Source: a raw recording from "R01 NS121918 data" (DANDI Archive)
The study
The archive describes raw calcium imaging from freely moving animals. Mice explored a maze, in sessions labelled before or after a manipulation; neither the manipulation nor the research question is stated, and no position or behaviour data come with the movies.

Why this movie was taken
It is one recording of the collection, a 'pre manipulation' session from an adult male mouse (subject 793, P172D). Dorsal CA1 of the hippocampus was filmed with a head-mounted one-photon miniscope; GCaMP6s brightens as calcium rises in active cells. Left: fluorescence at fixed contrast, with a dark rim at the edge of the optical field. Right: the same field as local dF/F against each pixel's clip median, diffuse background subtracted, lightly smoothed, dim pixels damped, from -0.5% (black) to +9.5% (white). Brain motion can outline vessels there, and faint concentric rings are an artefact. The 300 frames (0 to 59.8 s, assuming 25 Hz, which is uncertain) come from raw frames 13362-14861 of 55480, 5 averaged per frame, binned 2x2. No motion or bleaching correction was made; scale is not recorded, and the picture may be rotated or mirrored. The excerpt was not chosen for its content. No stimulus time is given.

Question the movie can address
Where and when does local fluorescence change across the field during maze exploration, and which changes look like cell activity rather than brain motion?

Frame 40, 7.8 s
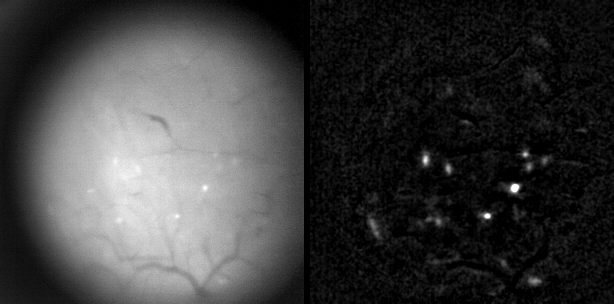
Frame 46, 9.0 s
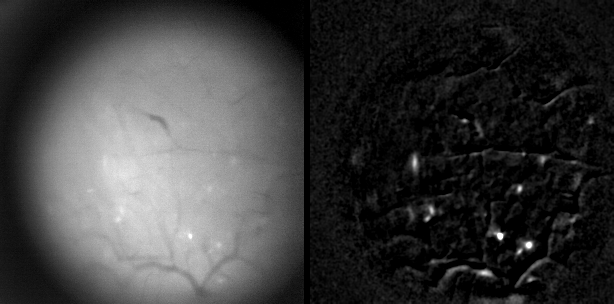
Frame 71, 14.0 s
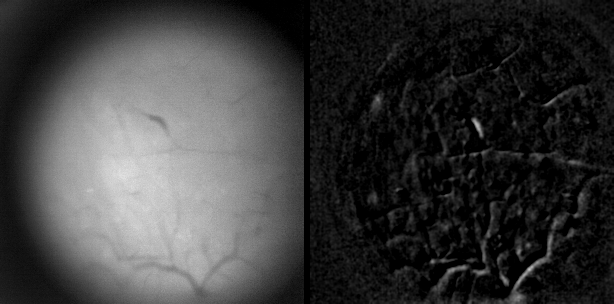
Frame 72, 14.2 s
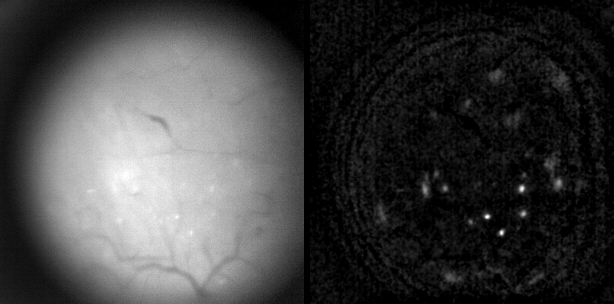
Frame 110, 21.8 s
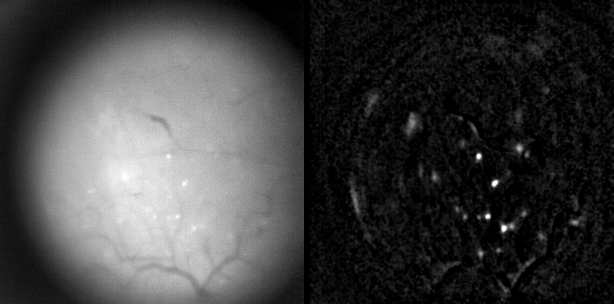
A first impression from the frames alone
The 7.8 s population pattern returns at 27.0 s, with part of it at 23.8 s. Seen: about seven or eight spots match between 7.8 and 27.0 s: the strong central cell, the cell between the branches, a cluster of three far along the thin vessel, two toward the bright tissue and a patch below them. At 23.8 s the central cell, the between-branches cell, some thin-vessel members and the bright-tissue patch are also present. The notes traced only single cells across these times. Outlines are strong at 23.8 s along different edges from 27.0 s, and weak at 7.8 s, so one shared focal position is a poor explanation. Inference: a recurring ensemble, probably linked to place or state.

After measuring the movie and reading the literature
Same hippocampal cell group keeps coming back
In one mouse exploring a maze, the set of hippocampal cells lit at 7.8 s lights up again almost completely at 27.0 s (7 of 8 sources) and in part at several other moments within the minute, most likely because the animal keeps returning to the same place, though its position was not recorded.

What the pattern means cannot be tested here: the record holds no position, speed, heading or maze plan. What was seen can be.

The first reader thought that the cells lit at 7.8 s return together at 27.0 s and in part at 23.8 s. They do. I registered the fluorescence on its vessels and took local traces from 77 cell-like sources, 75 after merging duplicates. Seven of the eight sources active at 7.8 s are active at 27.0 s, and five of eight at 23.8 s. The display panel shows the same spots. Thirteen sources take part in both passages and peak in nearly the same order (rho 0.81, p 0.0007); the passages match for 1.6 to 2 s and then diverge.

One matching pair picked from a whole minute proves little: pairs scoring 0.90 arise in 5% of time-shifted data sets. The stronger evidence is repetition. From 14.2 s on, the 7.8 s pattern returns nine times at moderate similarity, against at most four in 1000 shifted data sets, and three times strongly, against at most one. Half of the cells predicts the other half (0.54, against -0.02 elsewhere).

Brain motion is a poor explanation. Regressing out shift and vessel contrast leaves 0.81 at 27.0 s, and eleven frames with the same shift as frame 136 do not show the pattern. The frames are not copies. But four later returns share a sideways image shift of -0.70 to -0.95 px, which a common movement could produce, and axial motion was judged only indirectly.

Dorsal CA1 cells are known to fire when an animal revisits a location, so I infer returns to one place, perhaps with heading, at about 75%. A repeated action is the main rival, about 15%. Membership varies: of nine sources followed, two fire at all nine passages compared, others at two to eight. This hints at alternating routes, but that idea was formed after looking (p 0.019, four excursions), and its prediction before 7.8 s failed.

In other mice, states recur above chance in two of three movies, one clearly and one modestly; forward order is clear in only one.

Recurring CA1 states read without behaviour, then tied to place and running direction, are published (PMC6802184), as is place activity over repeated visits in free exploration (PMC8775446). No source paper was found. Nothing new in principle remains: the finding is real but ordinary. Tracking video and the rest of the 55,480-frame session would separate place from action.

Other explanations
1. Recurring action or state (turn, pause, rearing), not place: about 15%. For: four returns share a sideways image shift of -0.70 to -0.95 px, as a common movement might give; match lasts only 1.6-2 s. Against: first passages have a different shift, and same-shift frames do not show the pattern. Cannot be excluded.
2. Repeated maze element (similar corners or arms giving place-field repetition): a variant of place coding, inseparable here, within the 75%.
3. Focal plane or brain motion as full cause: about 3%. Against: regression leaves 0.81 at 27.0 s; 11 same-shift frames reach only 0.04. Axial movement was judged only through vessel contrast (0.976-1.008).
4. Chance overlap: under 1% for the set of returns (9 vs null maximum 4); a single selected pair would not exclude chance.
5. Projection, averaging or excerpting: averaging 5 raw frames blurs order below 0.2 s but cannot create a recurring set; scattered light in one-photon projection can merge or duplicate cells, hence the merging to 75 sources; median-of-clip baseline was also used by me; a one-minute excerpt fixes the number of returns seen, not their existence. Copied frames under 1%. The brightness and position step at 14.0-14.2 s lies between the 7.8 s passage and all later ones, so the times across it may not be continuous, but the match spans it.
6. Offline replay: about 2%; 5 Hz cannot resolve it and passages last seconds.
Remainder: unidentified shared variable, about 4%.

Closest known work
Nearest: PMC6802184 (opened passages): CA1 GCaMP6 miniscope in mice on a linear track; analysis without position shows ensemble states recurring in a cyclic pattern, then matched to places, running directions and behaviours. Same: recurring CA1 states read without behaviour. Differs: they verified against position on a known track; here one minute, unknown maze, no check. Left as new: nothing of principle, only another example.
PMC8775446 (opened passages): CA1 miniscope, GCaMP6s among indicators, free exploration of a circular track; place fields over repeated visits and population embedding. Differs by having position.
PMC7229120 (opened passages): CA1 miniscope GCaMP6f, figure-8 alternation; splitter cells depend on trajectory at the same place. Resembles the sources that join only some returns; differs by known trajectories.
PMC12884766 (opened passages): one-photon dorsal CA1 in complex mazes, multi-field cells.
PMC12040320 (opened passages): rat tetrodes, place-field repetition at similar alleys and intersections; source of rival 2.

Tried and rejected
- Single-pair significance: the best pair in shifted data reaches 0.90 at the 95th percentile, so the 7.8/27.0 pair alone is not proof.
- Common entry and exit sequences at all returns: time-warped similarities rarely exceed the 95th percentile of random pairs and never the 99th.
- Whole-excursion matching: like-type pairs (0.30, 0.31) reach only about the 90-95th percentile.
- Alternating arms: post hoc p 0.019 over 4 excursions, prediction failed.
- Forward order as a general property: clear in 1 of 3 other movies, on rises; the earlier line score did not test direction itself.
- Reverse sequences between close visits: windows overlap in time, not interpretable.
- Camera-noise duplicate test before fixed-pattern removal gave about 0.8 for every pair; redone, where adjacent or unrelated frames can reach 0.3-0.4 from residual signal.
- Checks failed on code errors.
- Positive control: the measure shows the unchanging 9-14 s epoch as a block.

